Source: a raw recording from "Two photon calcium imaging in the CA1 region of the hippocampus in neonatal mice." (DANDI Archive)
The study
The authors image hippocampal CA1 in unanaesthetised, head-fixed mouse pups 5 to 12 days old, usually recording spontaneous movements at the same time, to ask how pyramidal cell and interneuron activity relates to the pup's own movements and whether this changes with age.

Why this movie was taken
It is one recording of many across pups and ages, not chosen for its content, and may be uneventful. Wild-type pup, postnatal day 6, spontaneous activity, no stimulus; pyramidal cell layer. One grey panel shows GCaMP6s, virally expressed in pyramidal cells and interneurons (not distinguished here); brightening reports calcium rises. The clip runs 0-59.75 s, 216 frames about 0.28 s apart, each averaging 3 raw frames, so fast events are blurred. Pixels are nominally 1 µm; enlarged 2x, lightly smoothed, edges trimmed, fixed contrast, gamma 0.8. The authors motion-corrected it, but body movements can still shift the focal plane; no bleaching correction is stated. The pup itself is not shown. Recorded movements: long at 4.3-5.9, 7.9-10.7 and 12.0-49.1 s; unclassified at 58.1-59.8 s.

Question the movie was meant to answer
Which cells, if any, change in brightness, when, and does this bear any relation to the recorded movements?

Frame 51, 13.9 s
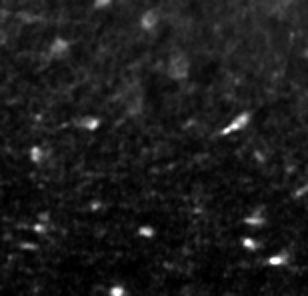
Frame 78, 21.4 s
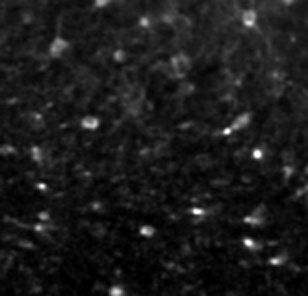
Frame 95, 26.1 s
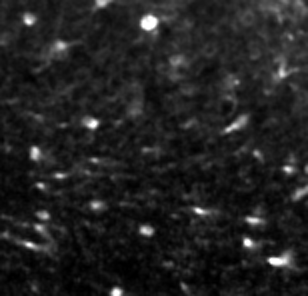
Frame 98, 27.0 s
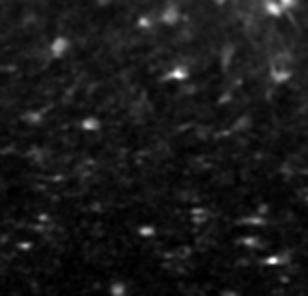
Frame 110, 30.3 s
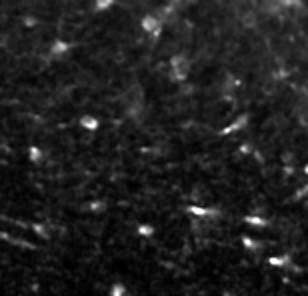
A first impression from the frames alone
Two largely separate populations: a sparse ensemble active through the long movement, and a much larger burst population that mostly leaves it out. Seen: the cells recruited at 8.9-15 s and bright for much of the long movement are mostly not among the bright cells at 58.9-59.8 s. The tapered cell, the left ring-shaped soma, the lower-middle soma and the lowest right-hand cell stay dim or unrecognisable, while dozens of previously invisible small rings and spots light up. The rod-like structure and bottom-edge cell are in view both at 10-13.6 s and at 58.9-59.8 s, so the plane is similar. Possible exceptions are the lower band beneath the intensely bright right-hand cell, which lights at 58.9 s, and a soma site near the lower right. Inference: the first group, with filled, elongated or process-bearing shapes, could be interneurons or early-maturing cells driven by sustained movement or arousal. The burst could be the general pyramidal population responding to a shared volley. The notes compare the size of these events but not their membership.

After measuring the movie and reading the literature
Movement cells and burst cells partly overlap
In a six-day-old mouse hippocampus, four bright cells lit through a long movement stay dark when many other cells flash together at a later movement, but 5 of 17 movement-recruited sites do join in, no fewer than among other active sites, so the two groups are not shown to be separate.

The test that could settle this, overlap across many depth-matched bursts, cannot be run: the clip holds one long movement and about one second of one burst. What follows is a count from that single case.

A small set of sites comes on during early movements, stays active through the long movement at 12-49 s, and fades afterwards. At 58.1 s a new movement begins; the field doubles in brightness and 68 to 149 sites light, depending on threshold.

The named cells were read correctly. All 4 of 4 reach only -3 to 7% of their long-movement rise. They are also the brightest of the ensemble, which counts in favour of a separate group.

The generalisation is not supported. Of 17 sites recruited at 8.9-14 s, 5 join the burst and 12 do not. Among 63 other active sites, 12 join (p 0.34). Across 18 settings movement sites were never below pooled other sites, usually without a significant difference, although sites active at 0-8 s sometimes joined more often. So most movement cells miss the burst, but so do most other active cells. With 17 sites, modest avoidance could go unseen. Movement strength did not predict absence.

The same sites also skip other movements. At 0.8-1.7 s after onset, 4 of 17 respond at 4.3 s, 11 at 7.9 s, 11 at 12 s and 7 at 58.1 s. Absence at the end is therefore within the variation already present.

Two technical causes were weighed. The clip ends 1.7 s into the last movement, but at that latency all four named cells answered the 7.9 s movement and 8 of 12 prompt sites are still missing, so truncation is not the main reason. Focus shifts through 15-45 s, yet recruitment occurred near the resting plane and the burst background resembles rest. Averaging cannot produce the pattern; excerpting restricts it to one event.

In four other movies, movement sites join bursts about as often as other active sites (19/56 v 42/141; 12/27 v 11/33; 12/38 v 28/125; 15/34 v 29/79). Those movements are shorter.

The source paper, the nearest I opened, describes bursts and movement-driven activity at this age in both cell classes, but I found no cell-by-cell overlap. In another CA1 study a cell joins about 10% of bursts at P4, so missing one burst is ordinary (inference).

Cell class and mechanism are untested; there is no label. My reading is variable participation of movement-responsive cells plus a burst that recruits mostly new sites. Four cells spared from bursts remain possible.

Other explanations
1. Clip ends too soon (1.7 s after onset). For: at 4.3 s, tapered, lower-middle and lowest right gave 0.005, 0.024 and 0.019 in the same window. Against: at 7.9 s all four named cells responded promptly (tapered 0.046-0.073, left ring 0.082, lower-middle 0.041, lowest right 0.329), and 8 of 12 prompt sites are still absent. Main cause about 10%; may explain the mid-band cell, which was late in both earlier movements.

2. Focal shift. For: mid-movement texture differs; |r| with the depth index is 0.5-0.7 for 6 of 12 traced sites. Against: recruitment at 8.9-14 s was near the resting plane and the burst background resembles rest. Not excluded for single thin structures: burst correlation with rest (0.65) is imperfect, partly because new cells light up. Main cause about 10%.

3. True class split (interneurons or early-born cells) for some non-joiners. For: tapered or filled shapes and sustained activity; four brightest all silent. Against: joiners include filled and process-bearing shapes; no label. About 10-15%; untestable here.

4. Bright-neighbour contamination: the 'upper band' beside the soma that turns on at about 56.4 s was excluded from a check, 23 and 32 main-movie tests.

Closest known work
Nearest: PMC9363116 (opened, passages), same dataset. Same: bursts and movement-driven activity at P5-6 in both cell classes. Differs: population averages at movement onset. Left as new: only a cell-by-cell count for one movement and one burst, which shows no separation.

PMC9762703 (opened, passages): CA1 two-photon, Emx1 cells, nitrous oxide. At P4 each cell joins about 10.3% of network bursts; patterns partly recur as motifs. Same: most cells miss any one burst. Differs: movement minimised, no movement ensemble.

PMC7486410 (opened, passages): early-born GABA cells; in adult CA1 in vivo they are activated by locomotion and 8/9 join SCEs, opposite to exclusion. Differs: adult, labelled.

PMC6320070, PMC4995095 (abstracts only): neonatal rat M1 and cuneate respond to twitches, not wake movements; not CA1. PMC7438055 (abstract only): DeepCINAC.

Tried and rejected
Avoidance: no setting gave movement sites a lower rate than pooled other sites (0 of 18), but sites at 0-8 s were higher in some settings. Positive overlap: jitter null gave above-chance (8-9 of 27) but its quiet-period control was also high (7 of 27, 26% v 4%), so I do not claim it; likewise a check jitter results (two of 16 with p above 0.05) are superseded by a check. Positive control worked: 11 of 27 recur in the 4.3 s movement v 3% by jitter. Truncation as main cause, which I first favoured, rejected by a check. Lateral motion at most 1.4 px. Registration of rec_15974680 failed (peaks 0.054-0.072).

Processing: averaging 3 frames blurs onsets by about 0.28 s and cannot create or remove a rise lasting 4 frames; fixed contrast saturates few pixels (at most 0.18% a frame) and could only flatten bright cells; my local-background filter could hide weak rises under the brighter neuropil; excerpting limits the test to one truncated burst, the chief weakness.

